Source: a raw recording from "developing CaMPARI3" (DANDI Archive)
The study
CaMPARI is a fluorescent calcium sensor that violet light converts permanently from green to red while calcium is high. Its fluorescence also dims reversibly on binding calcium, opposite in sign to GCaMP. To develop CaMPARI3, the authors expressed CaMPARI1 and candidate variants in mice with viral vectors and compared them by two-photon imaging in visual cortex.

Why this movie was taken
It is one of many recordings for comparing variants. Living mouse phpV10-6 (P60) carries CaMPARI1 variant 10, delivered by retro-orbital PHP.N-capsid virus. Imaging at 950 nm, 80 µm deep by the recording's name, during visual stimulation (type and timing not stored). Left: fluorescence. Right: same area, fall below each pixel's 85th percentile in noise units, so dimming appears white. The clip runs 0-59.6 s, 150 frames 0.4 s apart, each averaging 12 raw frames (first 1800 of 9640). It is a 172x172 px crop of 512x512, enlarged 2-fold, placed to include the clearest local dip in the authors' traces, so not a random sample. Smoothed in space and time; fixed contrast; no motion or bleaching correction. Mottle is noise; movement, bleaching, stray light or vessel shadows can also show. Scale not recorded; the view may be rotated or mirrored.

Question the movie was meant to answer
Does this variant's fluorescence change during visual stimulation, and if so where, when and how?

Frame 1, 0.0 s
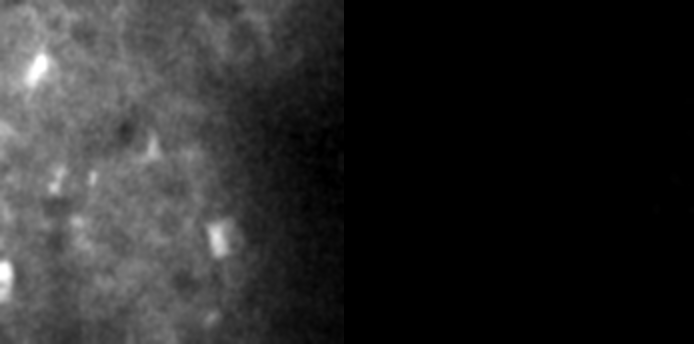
This is the living visual cortex of a mouse at about 80 µm depth, probably layer 1, where apical dendrites of deeper pyramidal cells meet incoming axons among sparse interneurons and glia. CaMPARI variant 10 fills the virus-infected cells, so the diffuse, fine-textured glow is mostly neuropil: many processes too thin to resolve. A few compact, much brighter bodies are probably strongly expressing cells or thick dendrites, though autofluorescent deposits could look similar. Small dark gaps may be vessels or unlabelled somata, and the broad dark flank is perhaps the shadow of a surface vessel.

When visual input makes neurons fire, voltage-gated channels and, at synapses, NMDA receptors admit calcium. Calcium-bound calmodulin in the sensor then grips its partner peptide and lowers the chromophore's brightness, so activity should appear as dimming that recovers as pumps and exchangers clear calcium. The recording tests whether this variant dims, and whether in single cells or across neuropil.

The tissue now sits near its bright, low-calcium baseline: the dimming map is almost empty. That suggests little synchronous activity, but fluorescence not yet lost to bleaching would also leave the first frame high, and one frame cannot separate these.

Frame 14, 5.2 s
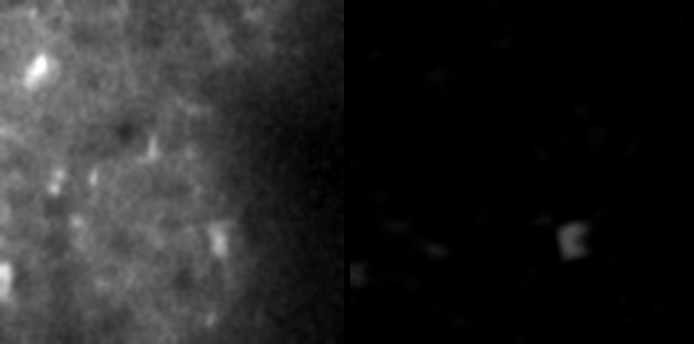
One bright cell or thick dendrite, beside the shadowed flank, has abruptly dimmed, probably because calcium rose inside it. Between 4.4 and 5.2 s it lost about 15% of its fluorescence and now stands out on the dimming map. In a neuron, a burst of spikes would open voltage-gated calcium channels and load the sensor this quickly.

It does not dim alone. The body at the opposite edge loses about 10% over the same steps, and the surrounding neuropil about 4%. The map hardly shows the neuropil's fall, because the tissue began well above the map's reference level. Synchronous input to many fine axons and dendrites could cause it, but so could less light reaching the tissue. The tissue had also drifted down by about 5% and partly rebounded before 4.0 s, so early bleaching or settling is present, though too slow and slight to explain the cell.

The field barely moves sideways during the onset, but a small focus shift cannot be excluded. Recovery would be the next test, and without stimulus timing this cannot be called a visual response.

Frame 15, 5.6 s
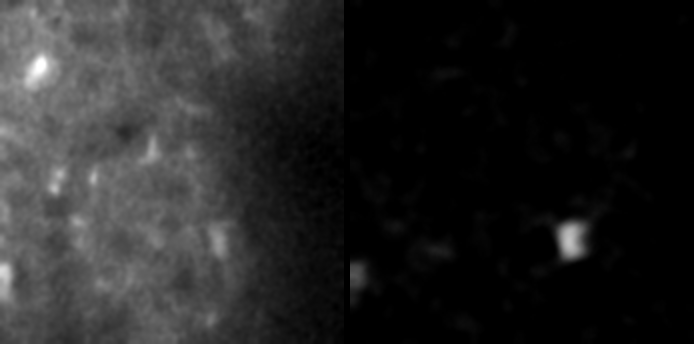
The cell or thick dendrite beside the shadowed flank is still dimming, so its calcium is probably still rising, or its sensor is still catching up with calcium that entered earlier. It is now more than a fifth dimmer than at 4.4 s. Continued firing would keep calcium channels opening faster than pumps can clear the ion. Slow calcium binding by the sensor could draw out the fall in the same way, and the smoothing in time also softens the onset.

The C shape has partly filled in, as expected if calcium rises through the whole structure, though a notch remains on the flank side. Neighbouring structures hold their places, which argues against sideways movement but not a focus shift.

The body at the opposite edge has lost about 15% since 4.0 s, and the neuropil and the brightest distant body a few per cent. That may be shared synaptic drive with the strongest calcium entry in two structures, or a small loss of light or focus across the tissue added to real calcium in those two. The flank cell's much larger fall cannot come from a uniform loss.

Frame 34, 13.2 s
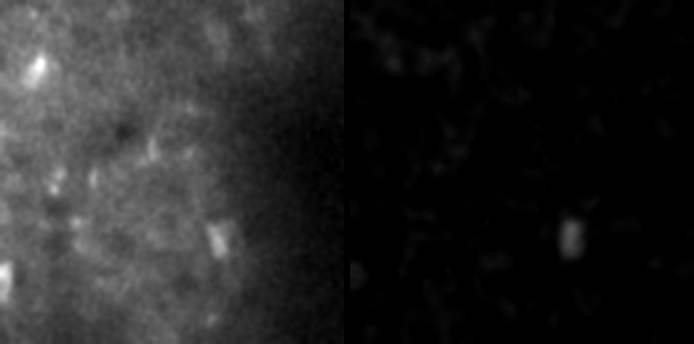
The cell or thick dendrite beside the shadowed flank has passed its calcium peak and has cleared a little over half of the load. Its fluorescence reached its low point, more than a quarter below the level at 4.4 s, by 6.0 s and held there to 7.6 s, then rose to about half-recovery near 10 s. Pumps and exchangers probably removed calcium once firing slowed, letting calmodulin release its partner peptide. Bleaching or permanent photoconversion would not reverse. Purified CaMPARI1 releases calcium at about 0.29 per second (PMC6202339), a time constant over 3 s, so unbinding from this related sensor could itself set much of this pace.

The cell then dims slightly again near 11.6 s and stays low to 13.2 s. A few more spikes, lingering calcium or a lasting focus offset could do this.

The body at the opposite edge troughs at 6.0 and 7.6 s and recovers alongside, which suggests shared input, though tissue movement could also reverse in both. The neuropil keeps its earlier loss of about 5% without rebounding, and the brightest distant body fades slowly. Both fit bleaching or settling better than a reversible calcium signal.

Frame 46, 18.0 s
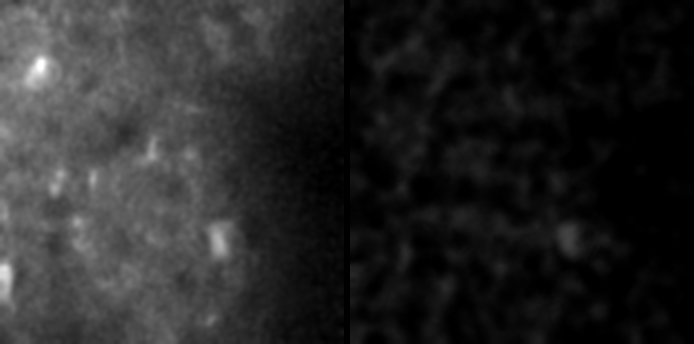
The cell or thick dendrite beside the shadowed flank nearly finishes clearing its calcium, and then a weak dimming spreads through the whole tissue. The cell brightens gradually from 13.2 s to 16.8 s. The stalled recovery was therefore a slow tail, which fits gradual extrusion of calcium, slow unbinding from the sensor or dwindling firing, and makes a lasting focus offset less likely.

From 16.8 to 18.0 s the neuropil loses about 3% of its fluorescence, the brightest distant body about 3%, the body at the opposite edge about 4% and the flank cell about 5%. Synchronous input, from a stimulus or an arousal change, could raise calcium across many fine axons and dendrites. However, structures of very different brightness dim by similar proportions. That is what a shared optical change would produce, such as a focus shift, less excitation or a widened surface vessel absorbing light. The tissue hardly moves sideways, and the patches' partial banding remains unexplained. Only persistence or a clean recovery would help decide, so this is not yet a neuropil response.

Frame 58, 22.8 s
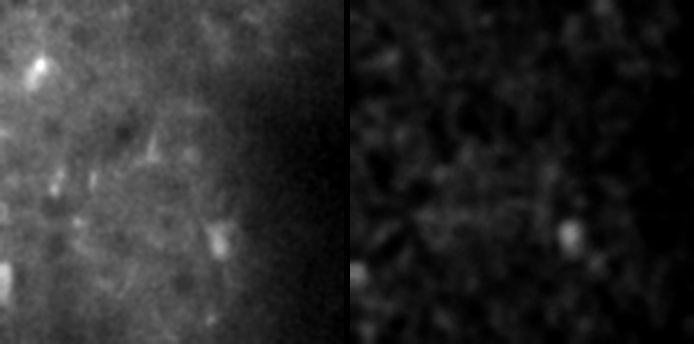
The cell or thick dendrite beside the shadowed flank has entered a second, smaller calcium rise. Its dimming near 20 s partly recovered by 21.6 s, without returning to rest, and then deepened by about 7% of its fluorescence by 22.8 s, far less than the first event. The signal is a compact, filled patch rather than a C, which fits calcium rising inside the body better than a shifted edge. A fresh burst of spikes reloading the sensor would explain it.

The body at the opposite edge began dimming around 20.4 s and reached its low level by 21.2 s, while the flank cell was still recovering. It then held that level as the flank cell dimmed. This weakens the earlier suggestion that shared input or common tissue movement drives both in step, though local movement at either site remains possible.

The neuropil did not recover from its step down at 18.0 s: it stayed about 3% lower and loses nearly 2% more with the flank cell at 22.0-22.8 s. A lasting step fits slow optical drift or bleaching, whereas the added fall could be synchronous calcium entry or another shared loss of light.

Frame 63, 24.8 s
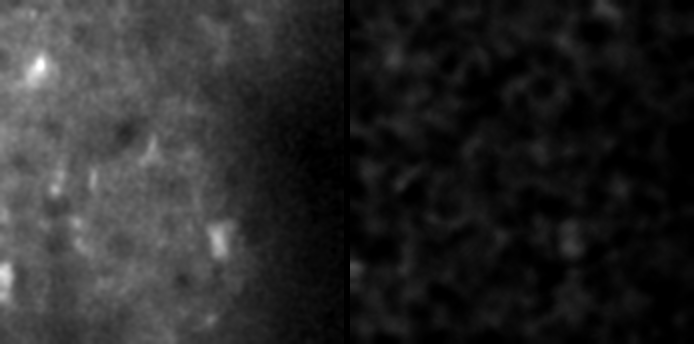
The cell or thick dendrite beside the shadowed flank is clearing its second, smaller calcium load. Its dimming holds through 23.2 s and eases by 24.0 s. By 24.8 s the body has regained most of the brightness it had just before this event, and pumps and exchangers probably now outpace entry. The first event left a tail lasting several seconds. A smaller load would be extruded sooner and leave less sensor to unbind, so the long tail perhaps came from prolonged firing or a larger load. A sensor that releases calcium over seconds, as purified CaMPARI1 does (PMC6202339), could still contribute to both.

The body at the opposite edge and the neuropil also brighten over the same two seconds. That partly restores the case for shared input ending, but also for common movement or changing light. The flank cell's dimming also spreads toward one corner at 23.6-24.0 s, so a small focus shift may contribute.

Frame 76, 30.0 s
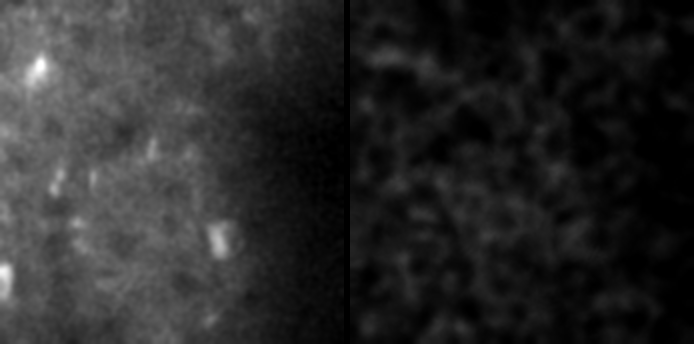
The cell or thick dendrite beside the shadowed flank clears its second calcium load, rests briefly, and then begins to dim again together with the tissue around it. It brightens steadily from 24.8 s to its best level for over 20 s at 28.8-29.2 s, so calcium entry had stopped outpacing extrusion. That level is only a few per cent below its first seconds, which shows that no large share of its sensor was permanently converted. The neuropil is about 10% below where it began, so some lasting loss, probably bleaching, has occurred.

Between 29.2 and 30.0 s the cell loses about 8% of its fluorescence, the body at the opposite edge about 6% and the neuropil nearly 3%, while the brightest distant body changes little. Synchronous input that also makes the cell fire would fit this unequal fall better than uniform loss of light. However, a streak runs along one edge of the brightest distant body, that body looks slightly displaced, and a nearby dark gap loses contrast. A small tissue or focus shift may therefore contribute, and a neuropil response remains unproven.

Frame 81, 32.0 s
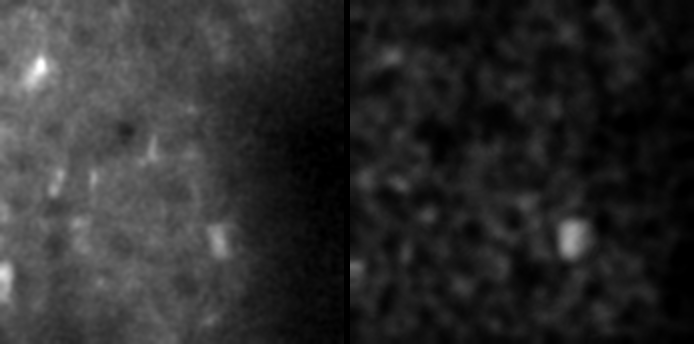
The cell or thick dendrite beside the shadowed flank loads calcium a third time, in what look like two steps. The fall already under way at 30.0 s brings it to a plateau at 30.4-31.2 s, and it dims further at 31.6 and 32.0 s, to nearly a fifth below its level at 29.2 s. Two bursts of spikes, the second adding calcium before the first load cleared, could produce this; so could continuous firing with slow sensor binding. The patch again begins with a notch on the flank side and partly fills in.

The body at the opposite edge dims in the same two steps, by about a tenth. Two separate structures stepping together suggests shared synaptic drive or a shared shift in focus. The neuropil eases slightly by 31.2 s but is again about 3% low at 32.0 s, so its dimming persists while the cell's grows. Its small, nearly constant loss cannot explain the cell's increasing signal.

A small spot near the cell dims from 30.8 s and weakens by 32.0 s, too faint to call a second responder.

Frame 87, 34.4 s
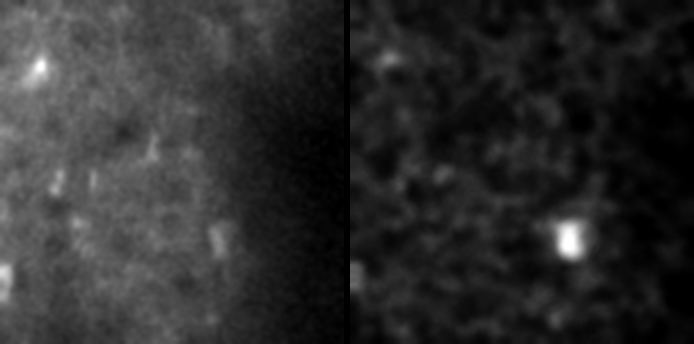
The cell or thick dendrite beside the shadowed flank keeps accumulating calcium, so its third event is now a slow ramp lasting more than four seconds. It dims at almost every step from 32.0 to 34.4 s, to about a quarter below its resting brightness, as deep as in the first event. That event reached its low point in under two seconds, so slow sensor binding alone does not easily explain this longer fall; sustained or repeated firing that outpaces extrusion is more likely.

A faint, narrow streak leading away from the cell dims from 32.4 to 33.6 s, then fades while the cell strengthens. It could be a dendrite carrying its own brief calcium rise. The shadowed flank darkens slightly at the same time, though, which favours a small widening or movement of a vessel's shadow edge.

The body at the opposite edge stays about a tenth dimmed and the neuropil about 3%, so shared drive remains possible. By 34.4 s the brightest distant body has lost part of its outline beside a new dimming spot, and the dark gap has blurred, so a small focus shift may add to the latest signal.

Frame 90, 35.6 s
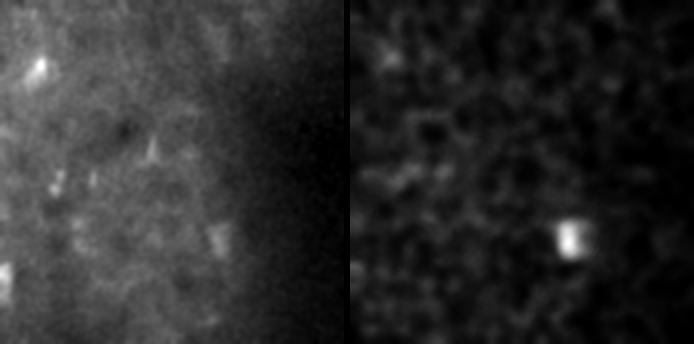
The cell or thick dendrite beside the shadowed flank has passed the peak of its third calcium load and is beginning to clear it. Its dimming holds near maximum at 34.4-34.8 s, then eases slightly through 35.2 and 35.6 s. Firing has probably slowed enough for pumps and exchangers to outpace calcium entry, so some sensor is returning to its bright, calcium-free state. Nearly nine-tenths of the dimming remains, so the cell is far from baseline.

The core brightens first, while the flank side of the body stays as dim as before. The notch reappears in the dimming map, but the fluorescence there has not recovered, so it is no evidence of faster calcium clearance in a thinner part. Over this second the dark gap regains contrast, and the spot on the brightest distant body weakens. The small focus shift suspected at 34.4 s may be reversing and may account for part of the peak, though not easily for the strong signal that persists.

The body at the opposite edge brightens a little too, while the neuropil stays about 3% low. That fits either weakening shared drive or the focus reversal.

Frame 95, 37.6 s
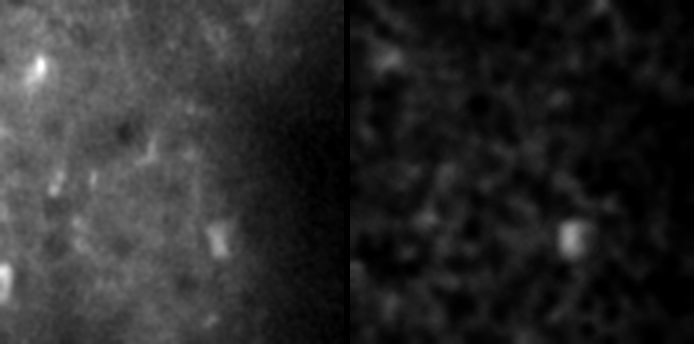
The cell or thick dendrite beside the shadowed flank stalls in its recovery, then clears roughly a quarter of its remaining third calcium load. Its dimming stays almost level from 35.6 to 36.4 s, eases at 36.8 s and falls faster through 37.6 s as the body brightens. A few further spikes probably kept calcium entry in balance with extrusion for about a second, and when they stopped, pumps and exchangers took over. Most of the deficit remains, so much of the sensor is still calcium-bound.

The flank side of the body begins to brighten only from 37.2 s, after the core. Meanwhile a thin bright process near the dark gap changes shape and a faint fibre near the cell becomes clearer, which suggests a slight focus change that could contribute to the recovery.

The body at the opposite edge stays nearly a tenth below its level at 29 s, and the neuropil about 3% below, neither recovering with the cell. Shared drive may still be holding them down, but so may a lasting optical change, and the cell's quicker recovery is its own.

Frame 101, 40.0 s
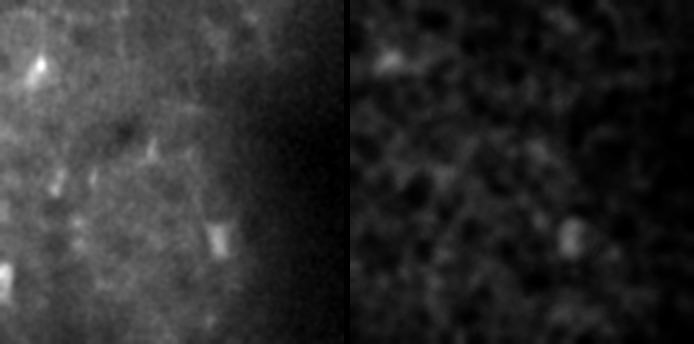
The cell or thick dendrite beside the shadowed flank is now in a slow tail of calcium clearance. After the faster change up to 37.6 s, it makes up only about a fifth of its remaining deficit by 40.0 s, while the body brightens slightly and regains its wedge-shaped outline. The first event left a similar tail but the smaller second one did not, which supports the idea that prolonged firing or a larger load slows recovery. Accumulated calcium, slow sensor unbinding or a few continuing spikes could each be responsible.

A small bright process in the neuropil, far from this cell, dims gradually from about 38.0 s, is clearest near 39.2 s and has recovered about half by 40.0 s. It could be a short dendrite segment or bouton with its own brief calcium rise. However, the dark gap nearby changes shape and the spot beside the brightest distant body strengthens, so slight movement is at least as likely. The wider neuropil stays about 3% below its level at 29 s, with no new wave of dimming.

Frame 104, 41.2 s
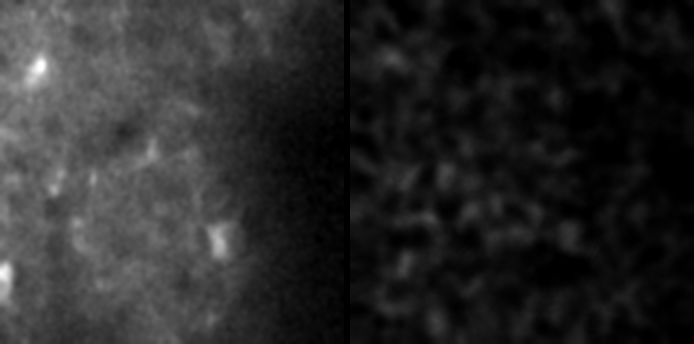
The cell or thick dendrite beside the shadowed flank has now cleared about two thirds of its third calcium load, about eleven seconds after that event began. Its brightness stays almost level through 40.4 s, then rises at 40.8 and 41.2 s, leaving only a faint mark on the dimming map. The slow tail is therefore giving way to a quicker recovery. Slow unbinding of calcium from the sensor should fade smoothly, so this hold and release could reflect a few late spikes that stopped, letting pumps and exchangers catch up.

However, the whole tissue brightens over the same steps: the body at the opposite edge and the brightest distant body gain about 3% and the neuropil more than 1%. Shared input ending could do this. So could a return of focus or light, as the rounder outline of the brightest distant body suggests, and this may account for part of the cell's apparent recovery.

Faint, short arcs appear in the neuropil toward the small bright processes from 40.8 s. While the tissue as a whole brightens, they look more like slightly shifted edges than synchronous calcium entry.

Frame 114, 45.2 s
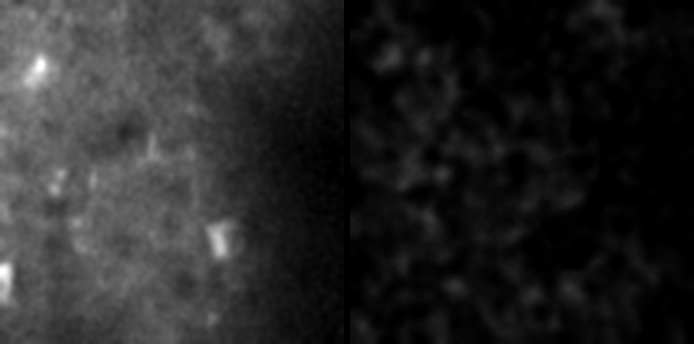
The cell or thick dendrite beside the shadowed flank finishes clearing its third calcium load, after one brief setback. It brightens to 42.0 s, dims by about 2% at 42.4-42.8 s, then rises steadily and by 45.2 s is nearly as bright and sharply wedge-shaped as at 29 s. Pumps and exchangers have probably brought calcium close to baseline, leaving most of its sensor calcium-free. Recovery from a third load makes permanent conversion or heavy bleaching unlikely in this cell, and shows that the variant can still report after repeated loads.

The setback is shared: the body at the opposite edge loses about 4% in the same second and the neuropil nearly 1%, and all recover together. A small volley of common input or a brief loss of focus or light would both look like this.

The faint arcs in the neuropil dissolve without spreading, as expected of noise or shifted edges. One small bright process keeps a weak dimming spot throughout. Lasting calcium in a thin neurite is possible, but a neighbouring process breaks into separate dots, so slight movement in depth is likelier.

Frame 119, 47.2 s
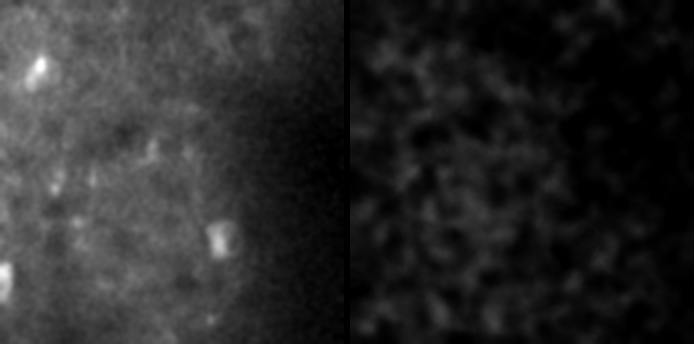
The flank cell completes its recovery and then dims together with the rest of the tissue. By 46.0-46.4 s it is as bright as at 29 s, and it leaves an empty hole in the dimming map, so most of its sensor is probably calcium-free. From 46.4 to 47.2 s it loses about 6% of its fluorescence. The body at the opposite edge and the brightest distant body lose about 3%, and the neuropil about 2%. The map understates the cell's fall because the cell began above its reference level.

Many fine axons and dendrites receiving synchronous input, or a change in arousal, could admit a little calcium together like this, and the cell's larger share could mean that it fired a few spikes. The patches look less banded than at 18.0 s. However, the cell's wedge-shaped outline becomes rounder and the small bright processes lose sharpness over the same steps. A slight focus shift or loss of light is at least as likely.

The cell also fell in step with the neuropil from 29.2 s, when a large load followed, so whether it goes on dimming now would test that link.

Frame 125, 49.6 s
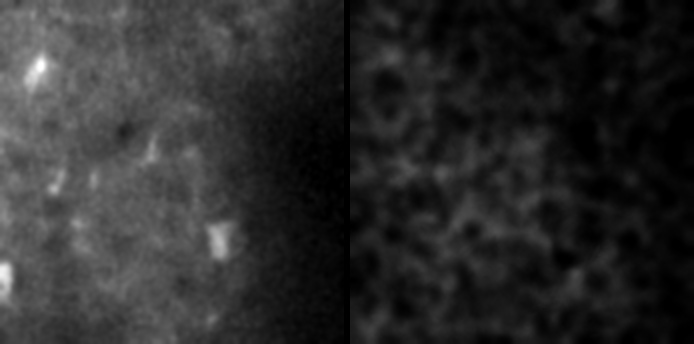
The whole tissue's weak dimming recedes and then returns, and the flank cell follows it both times without a large load of its own. The cell stays low at 47.6-48.0 s, regains about 3% by 48.8 s and loses it again by 49.6 s, while the neuropil recovers by 48.4 s and dims about 2% once more. Synchronous input in two short volleys could briefly load many fine axons and dendrites and slightly load the cell, with pumps clearing calcium between them.

The flank cell and the brightest distant body look like holes in the dimming map at 49.6 s, but their fluorescence has not been spared. The flank cell was dimmed for much of the clip, so its reference level is low; the brightest body's core is too bright for the display to show small losses. A general loss of light therefore remains a fair explanation. Focus is another: the flank cell regains its wedge shape and the dark gap sharpens as the dimming returns.

The large load that followed the joint dimming at 30 s has not followed here, so a weak shared dimming does not by itself predict one.

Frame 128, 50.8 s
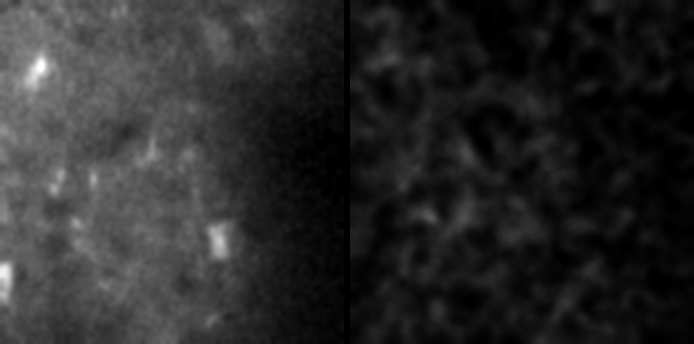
The tissue's second weak dimming begins to lift, and the fine axons and dendrites drift back toward their bright, low-calcium state. The neuropil is dimmest at 49.6-50.0 s and has regained over half of its 2% loss by 50.8 s. If synchronous input let in a little calcium, pumps and exchangers are clearing it within about a second, as after a small load. The flank cell reaches its low point slightly later, at 50.0-50.4 s, about 3% below 48.8 s, and has only started to recover; it took part weakly rather than resting throughout.

The narrow streak leading away from the cell, seen during the third event, dims again at 50.0-50.8 s. A dendrite with its own calcium rise is possible, but so is a vessel edge, since the cell shows only a slight change this time.

A spot strengthens at the edge of a small bright process, and short bars persist near it and beside the dark gap. However, an empty patch opens on the map right next to the bar by the gap, while the gap broadens. Paired loss and gain at an edge suggests a slight shift in tissue or focus, which also weakens the two-volley idea.

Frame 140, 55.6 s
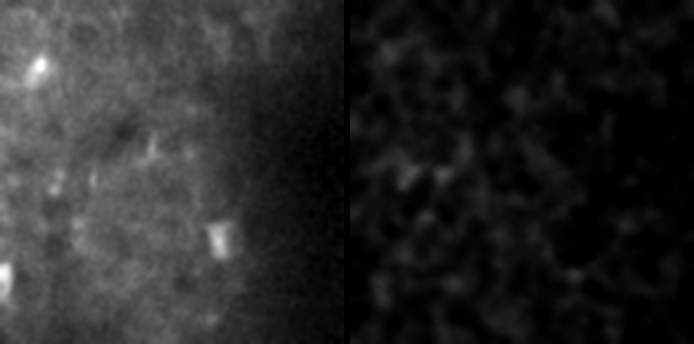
The flank cell carries no large calcium load and slowly brightens, while small bright processes around the dark gap dim. Three of them dim together at 53.2-53.6 s, by about 3-5%: two neighbours, and a third on the other side of the gap that recovers fully by 55.2 s. The two neighbours are still dimmed at 55.6 s. They could be thin neurites, perhaps of one neuron or sharing an input, holding a modest calcium load. However, the tissue drifts slightly sideways as all three dim and drifts back as the third recovers. A weak spot also appears at the edge of the brightest distant body at 54.0-54.8 s, so movement is the likelier explanation for the shared part. That the pair outlasts it counts only mildly for calcium.

The neuropil dips by about 1% near 53.6-54.0 s and recovers by 55.6 s, again as a weak, shared change.

The flank cell is bright and wedge-shaped, and a hole in the map means that it stands above its own reference level. It has had only small dips since about 44 s, so its large loads are irregularly spaced; without stimulus timing, this cannot separate visual from spontaneous firing.

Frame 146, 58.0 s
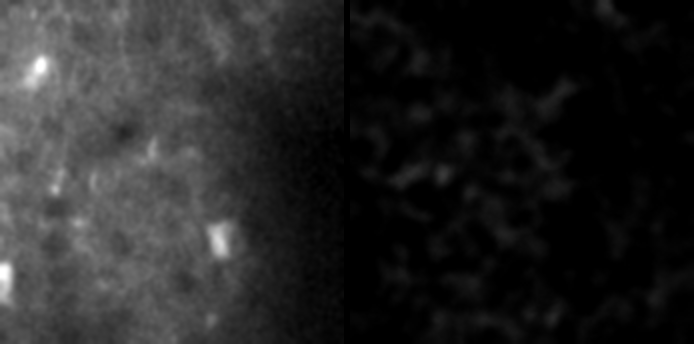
The whole tissue brightens toward its calcium-free state, and the flank cell and the body at the opposite edge do so most. Between 55.6 and 58.0 s these two gain about 6% and the neuropil more than 1%, so the neuropil's mottle thins, most clearly around the flank cell. Both bodies are now as bright as they have been since the first seconds. Low activity, with pumps holding calcium down in many processes, would produce this. However, the brightest distant body gains about 3% and even the shadowed flank brightens slightly, so better focus or more light reaching the tissue may contribute. The return also shows that the two bodies have lost little fluorescence for good.

The two small bright processes near the dark gap lose step with each other. The one farther from the flank cell is dimmed most at 55.6-56.0 s, then recovers part of its brightness. Its neighbour nearly recovers at 56.4-56.8 s but dims again from 57.2 s. Separate thin neurites could behave this way. However, the farther process also changes from separate dots into a thin line with a faint fibre running from it by 58.0 s, so a slight shift in depth is at least as likely.

